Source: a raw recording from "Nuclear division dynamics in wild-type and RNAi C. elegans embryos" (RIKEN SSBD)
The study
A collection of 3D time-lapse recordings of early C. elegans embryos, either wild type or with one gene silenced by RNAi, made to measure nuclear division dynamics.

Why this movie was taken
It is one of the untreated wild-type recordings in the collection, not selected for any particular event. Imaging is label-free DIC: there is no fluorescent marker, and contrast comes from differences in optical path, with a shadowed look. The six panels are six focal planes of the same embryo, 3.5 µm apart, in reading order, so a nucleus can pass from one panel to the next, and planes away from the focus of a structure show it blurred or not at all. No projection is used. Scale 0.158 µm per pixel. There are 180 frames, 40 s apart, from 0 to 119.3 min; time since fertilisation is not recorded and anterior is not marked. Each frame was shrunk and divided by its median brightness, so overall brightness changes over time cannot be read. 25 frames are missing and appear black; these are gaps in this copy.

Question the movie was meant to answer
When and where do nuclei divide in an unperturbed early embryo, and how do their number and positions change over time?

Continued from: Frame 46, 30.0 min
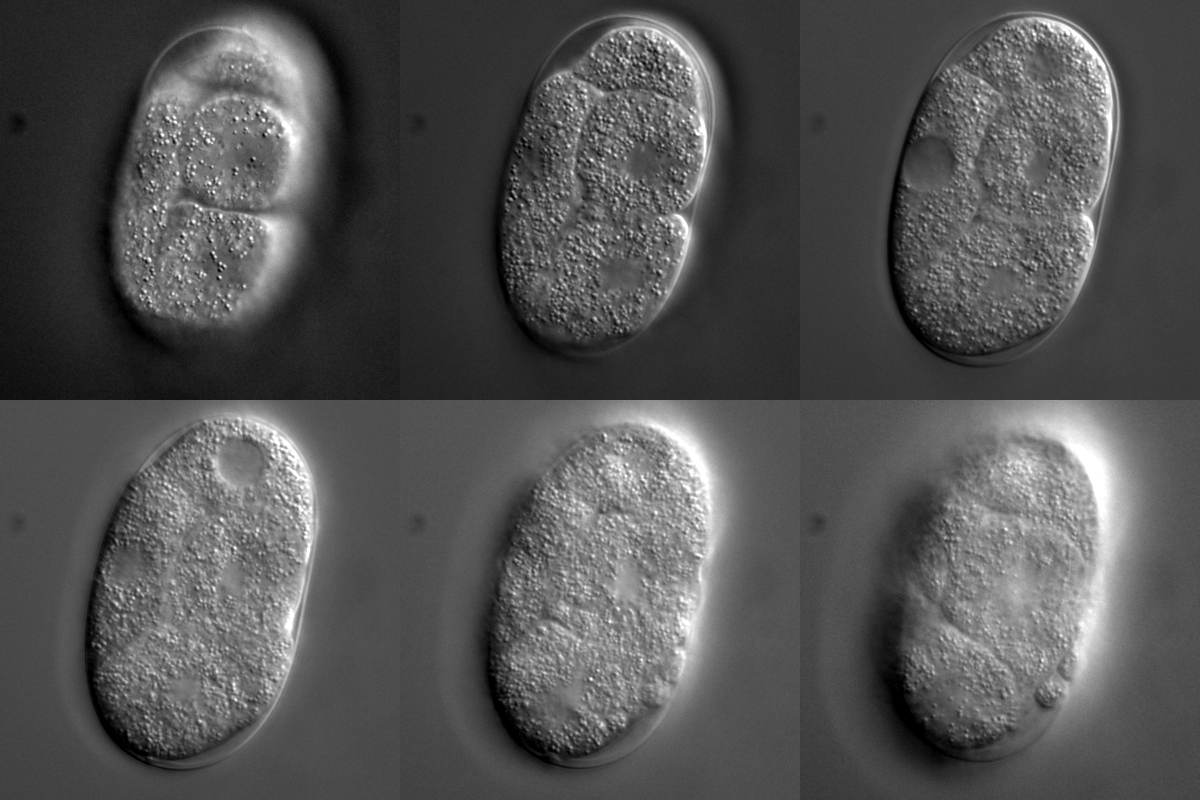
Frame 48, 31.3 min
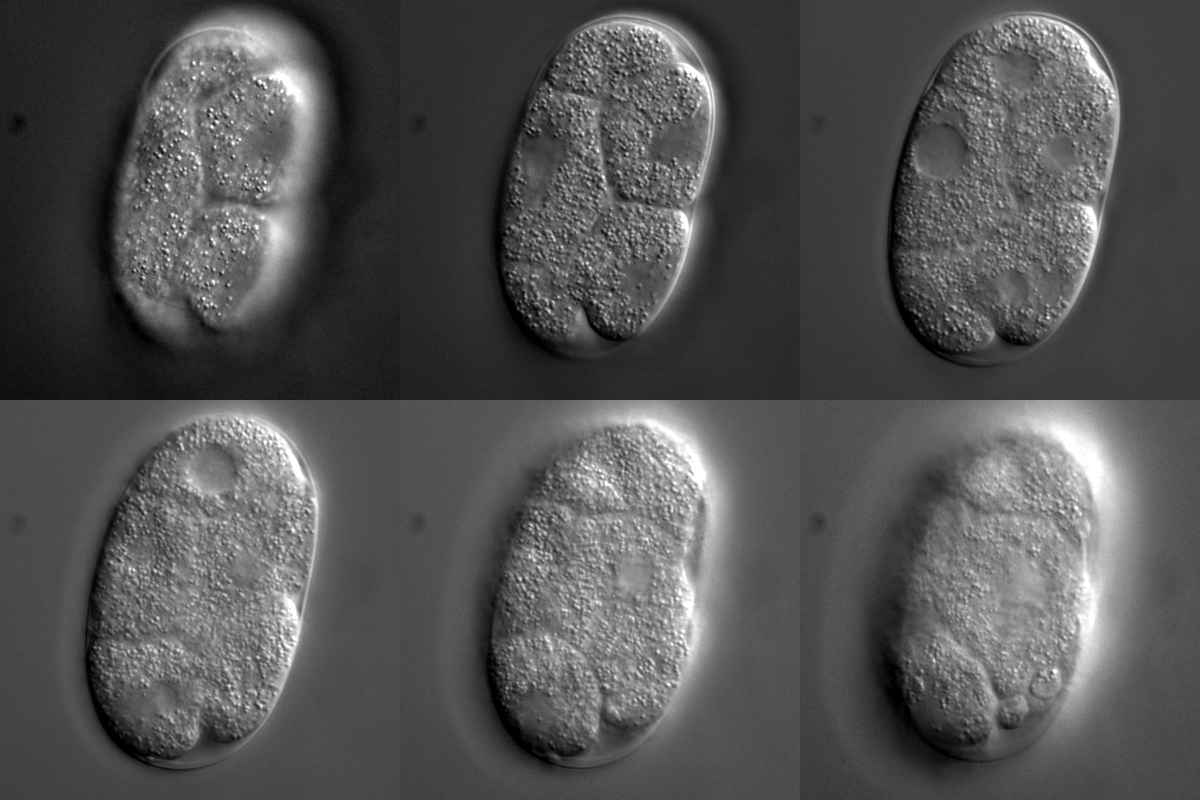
ABa has cleaved and ABp is at or near completion, so the embryo is probably at six cells: four AB granddaughters, EMS and P2. A sharp cleft now splits ABa from the anterior end, and small round nuclei have reformed in its daughters at different depths. ABp also shows two small clear nuclei, one in a middle plane and one deeper. Their new boundary is not seen edge-on, as expected if it lies nearly parallel to the focal planes, so full separation there is inferred. These nuclei support the earlier anaphase reading, and both divisions remain nearly synchronous.

ABa's deeper daughter lies ventral to its shallow sister, keeping the spindle's skew. The small bodies lodged in the deep anterior cleft are probably polar bodies.

EMS and P2 stay undivided, with large, round nuclei. P2's nucleus moves ventrally and a gap opens under its dorsal shell, partly reversing its earlier shift, perhaps because the dividing AB cells push it or because its centrosomes reposition the nucleus.

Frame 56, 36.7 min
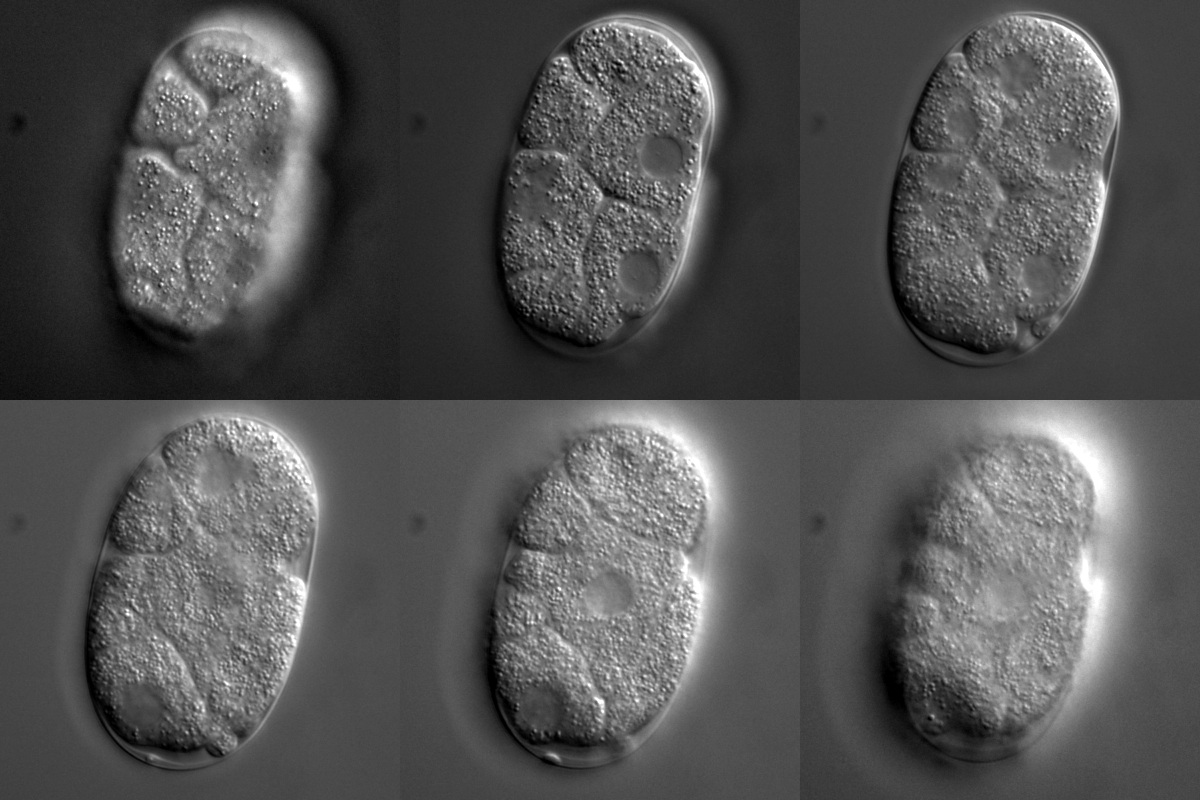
EMS has divided along the anterior–posterior axis into MS (anterior) and E (posterior), bringing the embryo to about seven cells, while P2 probably begins mitosis. EMS's round nucleus is intact at 32.0 min, then gives way to a ragged clearing by 33.3 min that remains elongated along the cell at 34.0 min, consistent with a spindle. At 35.3 min a furrow has cut deeply into EMS from its ventral, shell-facing surface while the inner side is still joined, so this ring also closes unevenly; a partition separates the daughters by 36.0 min. By 36.7 min each daughter has a small nucleus near their shared boundary. In other embryos, P2's Wnt and Src signals align the EMS spindle and make the neighbouring daughter E, the gut founder; the orientation here fits, though DIC shows no signalling.

P2's nucleus loses its crisp outline by 36.7 min, suggesting late prophase or envelope breakdown, but P2 has not divided.

The four AB granddaughter nuclei swell and become smooth and round in interphase. ABp's deep nucleus moves toward mid-cell, and its clear separation from its sister supports the completed division inferred earlier.

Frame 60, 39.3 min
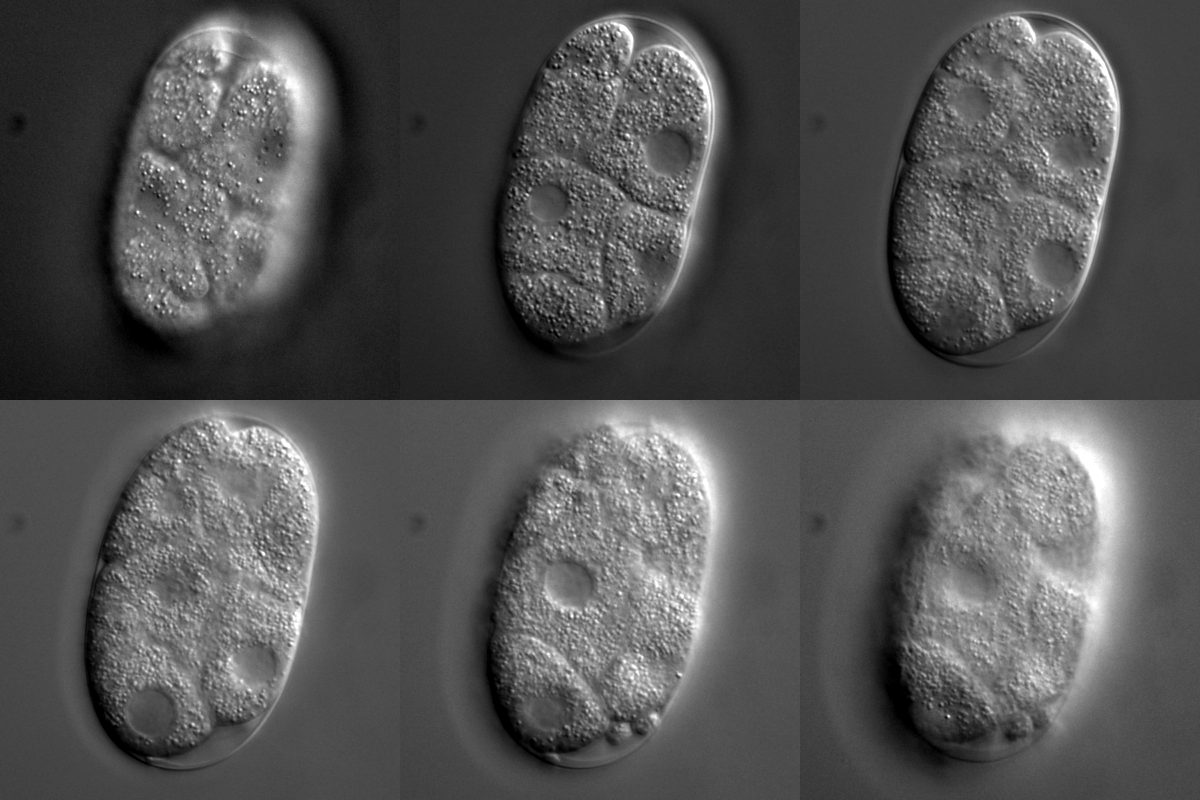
P2 has entered cytokinesis, taking the embryo toward eight cells. Its nuclear clearing stays indistinct at 38.0 min, and the posterior cortex dents by 38.7 min. A sharp cleft then appears by 39.3 min, deepest in the shallow planes, so the ring is probably closing unevenly or the division plane is tilted in depth. The cleft separates a ventral part beside E, probably P3, from a dorsal part, probably C. P2 rounding away from its neighbours could explain some of this, and complete separation is not established. P2 follows EMS by about 4 min, in line with the slower wild-type germline cycle.

The MS and E nuclei enlarge and leave their shared boundary, repeating post-mitotic centring. All four AB granddaughters remain in interphase with large, smooth nuclei. The two ABa daughters' nuclei come into focus in the same middle plane, one moving deeper and the other shallower, while ABp's deep nucleus shifts ventrally. Centrosome positioning or cell rearrangement could cause these shifts; DIC cannot separate them.

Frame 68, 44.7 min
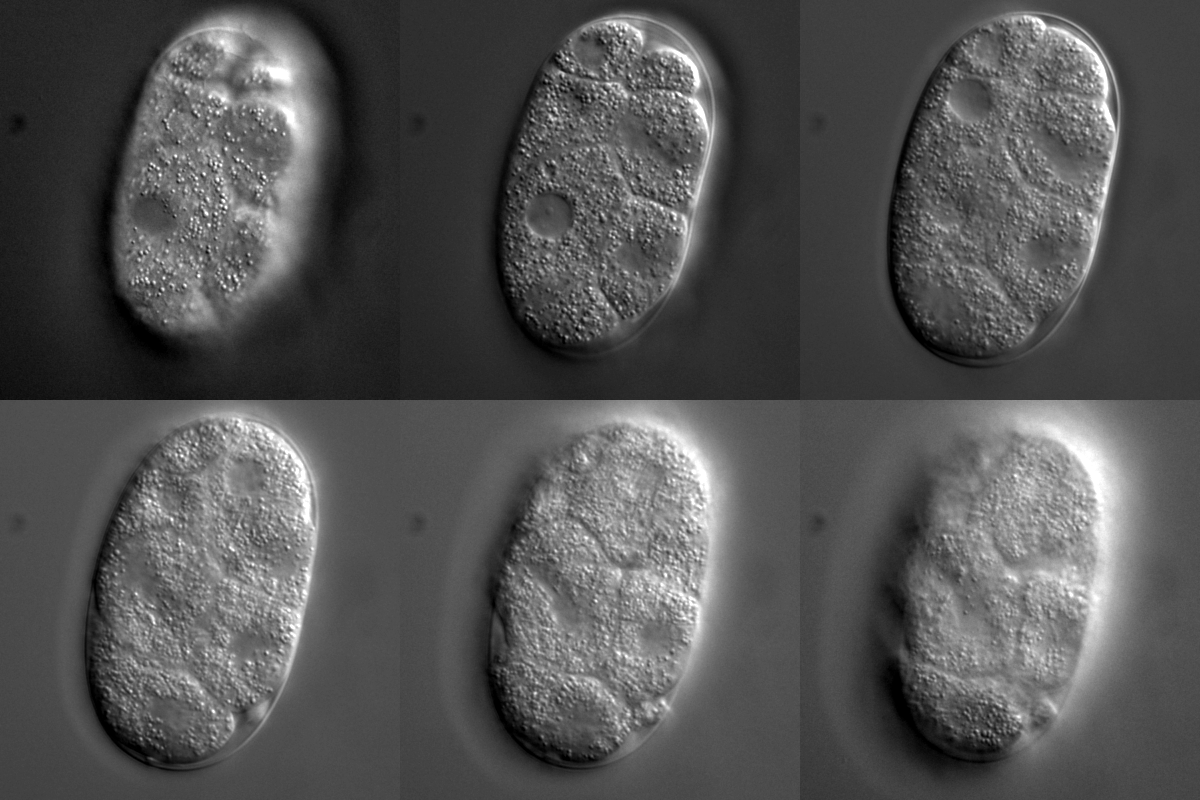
P2 completes or nearly completes its division, so the embryo is probably at eight cells. All four AB granddaughters then enter mitosis together. P3 now sits ventrally at the posterior with a small nucleus, while C lies dorsally and extends into the deeper planes, where its own nucleus is enlarging. C's greater extent fits another unequal P-lineage division.

The ABa daughters' and ABp's shallow daughter's nuclei lose their smooth outlines mostly between 42.7 and 44.0 min, and ABa's deeper, ventral daughter is perhaps slightly ahead. ABp's deep nucleus becomes an oblique, ragged clearing by 44.0–44.7 min, consistent with a forming spindle. The clearing in ABa's shallower daughter spans several planes, so its spindle may tilt in depth. No AB furrow is established.

MS and E remain in interphase with large, crisp nuclei, so the AB lead persists. This AB cycle, about 16 min between nuclear breakdowns, exceeds the previous 13 min. The sharpening cleft between C and ABp's shallow daughter probably reflects mitotic rounding.

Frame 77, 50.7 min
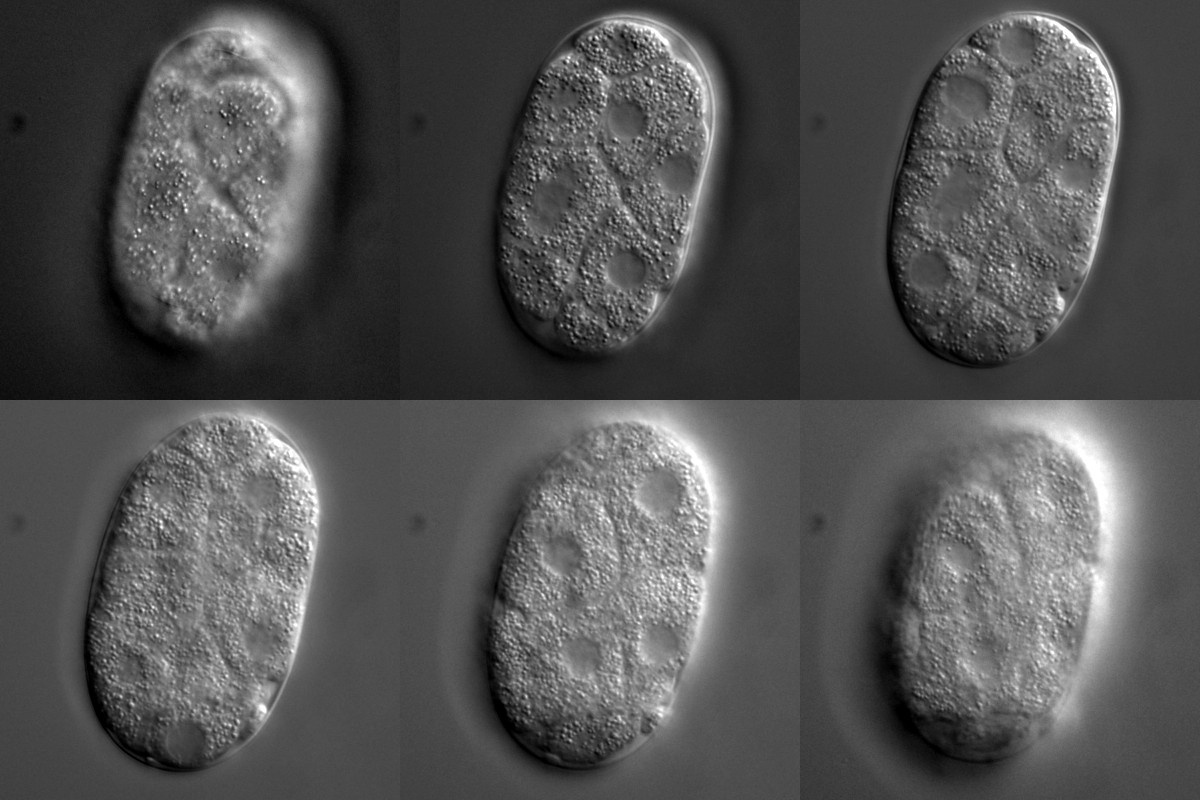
The four AB granddaughters have divided almost in step, giving eight AB cells and, with MS, E, C and P3, an embryo of probably twelve. By 46.0–46.7 min sharp clefts separate rounded cells on the shallow flank, small nuclei are back there by 47.3 min, and by 48.7 min they have reformed in the deeper AB cells too. Eight AB nuclei can be traced across the planes at 50.7 min. The missing frame at 45.3 min hides furrow onset, and full separation of every deep pair is inferred.

The shallow clefts then narrow and contacts straighten through 50.7 min, repeating the post-mitotic packing seen at four cells, probably as cortical tension falls and cadherin contacts spread.

MS is probably now in prophase: its nucleus, crisp at 46.7 min, swells to nearly twice its area in one plane and becomes ragged and slightly elongated by 50.7 min. E's nucleus, of similar size, is also softening but stays rounder, so it may follow closely. C and P3 keep smooth interphase nuclei, and P3's lies deeper and nearer the posterior pole than before. The order AB, then MS and E, then C and P3 persists.

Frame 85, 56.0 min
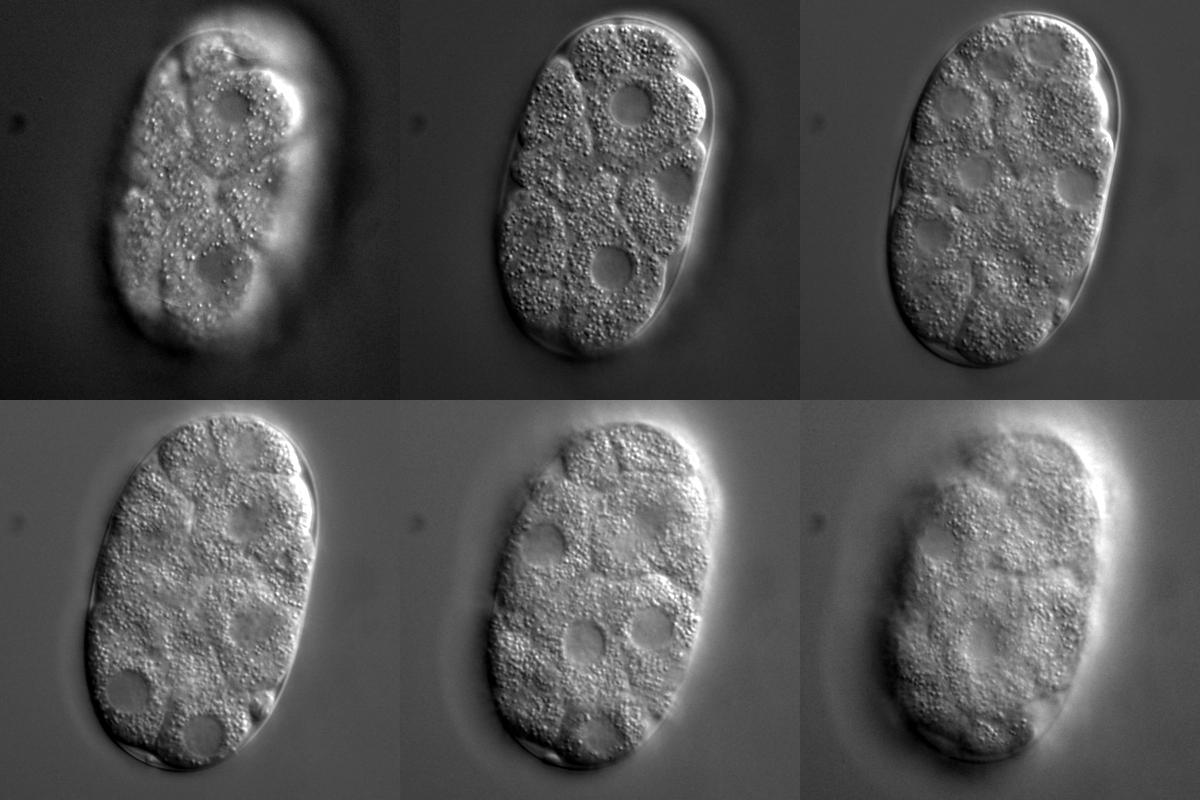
MS and E have divided in close succession, bringing the embryo to probably fourteen cells, while C follows toward mitosis. MS leads: its clearing is stretched into a spindle-like shape at 51.3–52.0 min, when E's is still only oval, and E's is drawn out in the same way by 53.3 min. By then a rounded cell, probably an MS daughter, bulges beneath the ventral shell behind a deep cleft. E cleaves at about 54.0–54.7 min, so it trails MS by roughly a minute; one missing frame between the two spindles leaves the exact interval open. By 56.0 min small nuclei have reformed in the MS and E region, though sister pairing is partly inferred. The MS daughter crowds the neighbouring ventral AB cell, whose nucleus shifts anteriorly and deeper, and the cleft then narrows as the cells repack.

C's nucleus, crisp at 53.3 min, turns blurred by 56.0 min while a gap opens beneath the dorsal shell beside it, suggesting prophase with cortical rounding. P3 remains undivided. All eight AB nuclei stay large and smooth in interphase, so their cycles still run together, separately from MS and E.

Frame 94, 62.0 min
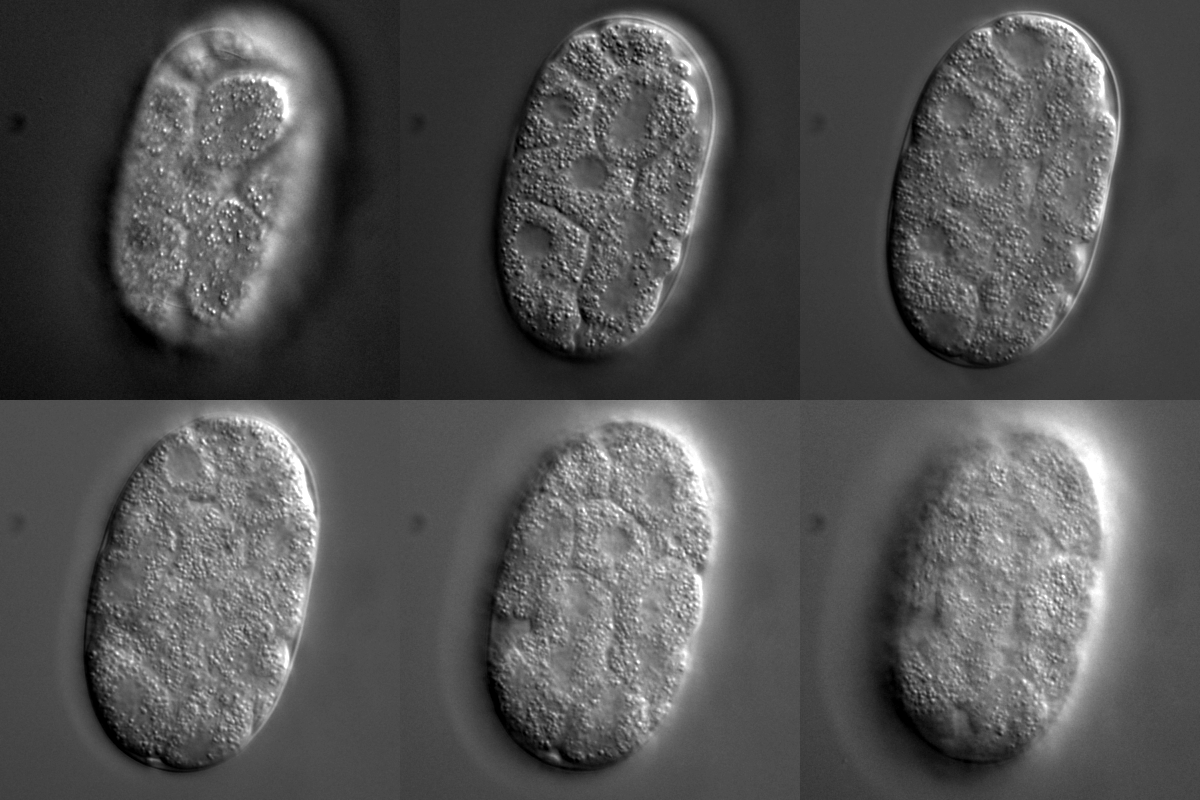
The eight AB cells have entered mitosis together, while C completes or nearly completes its division, bringing the embryo to probably fifteen cells before AB cleaves. C probably divides around 57.3-58.7 min: an oblique boundary appears in the deep posterior region and a cleft opens on its dorsal side, then narrows by 61.3 min as the cells repack. Pairing of its daughters is partly inferred.

Most AB nuclei are still round at 58.7 min, begin to blur around 60.0 min, and give way to ragged or elongated clearings by 61.3-62.0 min. This fits envelope breakdown followed by spindle assembly, with some cells perhaps already in anaphase; no AB furrow is established. The interval since the last AB breakdown is about 17 min, slightly longer than before.

Round nuclei persist in the ventral MS daughter and in neighbouring cells that are probably E daughters, so these lineages remain in interphase. Mitotic AB rounding may help explain the sharper boundaries around them. P3 shows no clear division.

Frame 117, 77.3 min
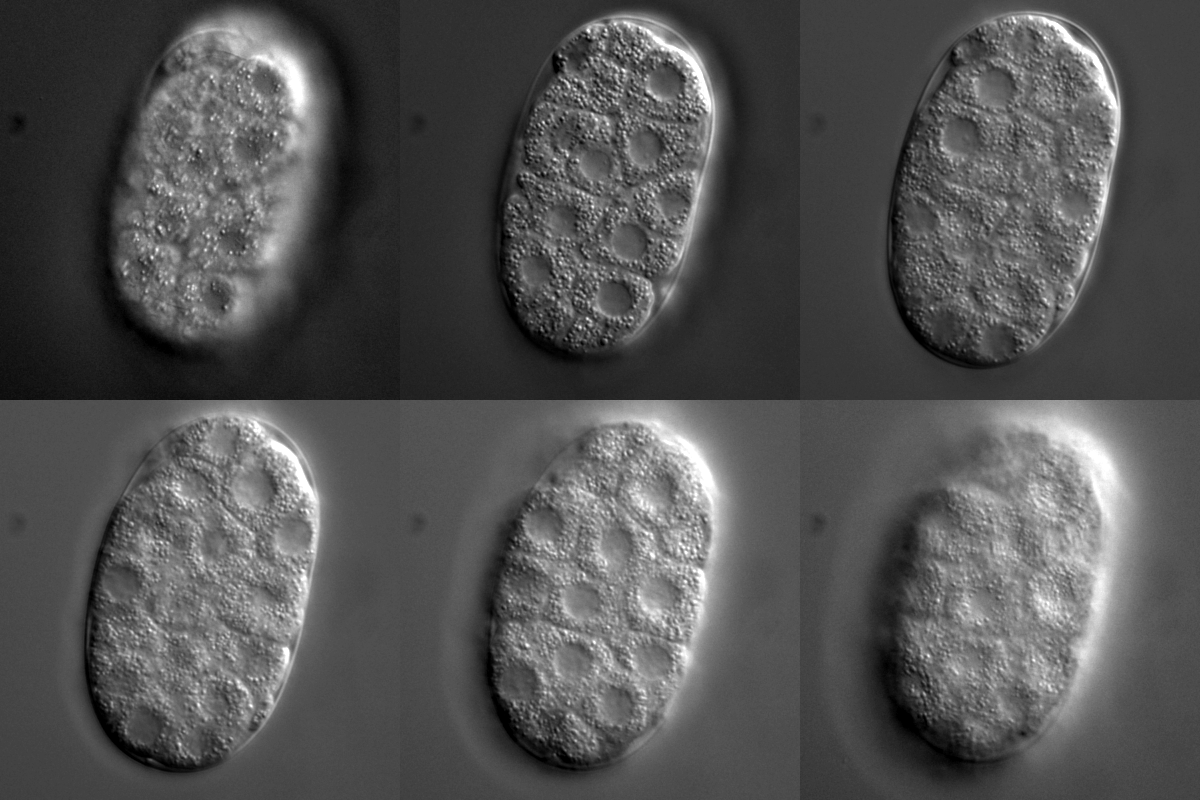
The eight AB cells complete their division, giving 16 AB cells and an embryo of probably 23. New boundaries and compact cells appear by 62.6–63.3 min, small nuclei show in several planes by 64.6–65.3 min, and these become large, round and smooth by 77.3 min. The AB cells therefore spend most of this interval in interphase.

A cleft and rounded lobes develop at the posterior tip between 64.6 and 67.3 min, probably P3 dividing into P4 and D, though sister nuclei cannot be paired.

From 72.0 min the MS daughters' nuclei lose their outlines, a ventral cell there rounds up and a deep cleft opens between it and its posterior neighbour, closing again by 77.3 min. By 75.3 min four small nuclei lie where the two large MS-daughter nuclei had been, so both have probably divided; if all these divisions finished, the total is about 26. In other wild-type embryos Ea and Ep begin to internalize ventrally at the 26-cell stage [PMC3583717], with apical contraction in those cells. The gap could partly reflect that, but MS rounding and cleavage suffice, and E internalization is not established.

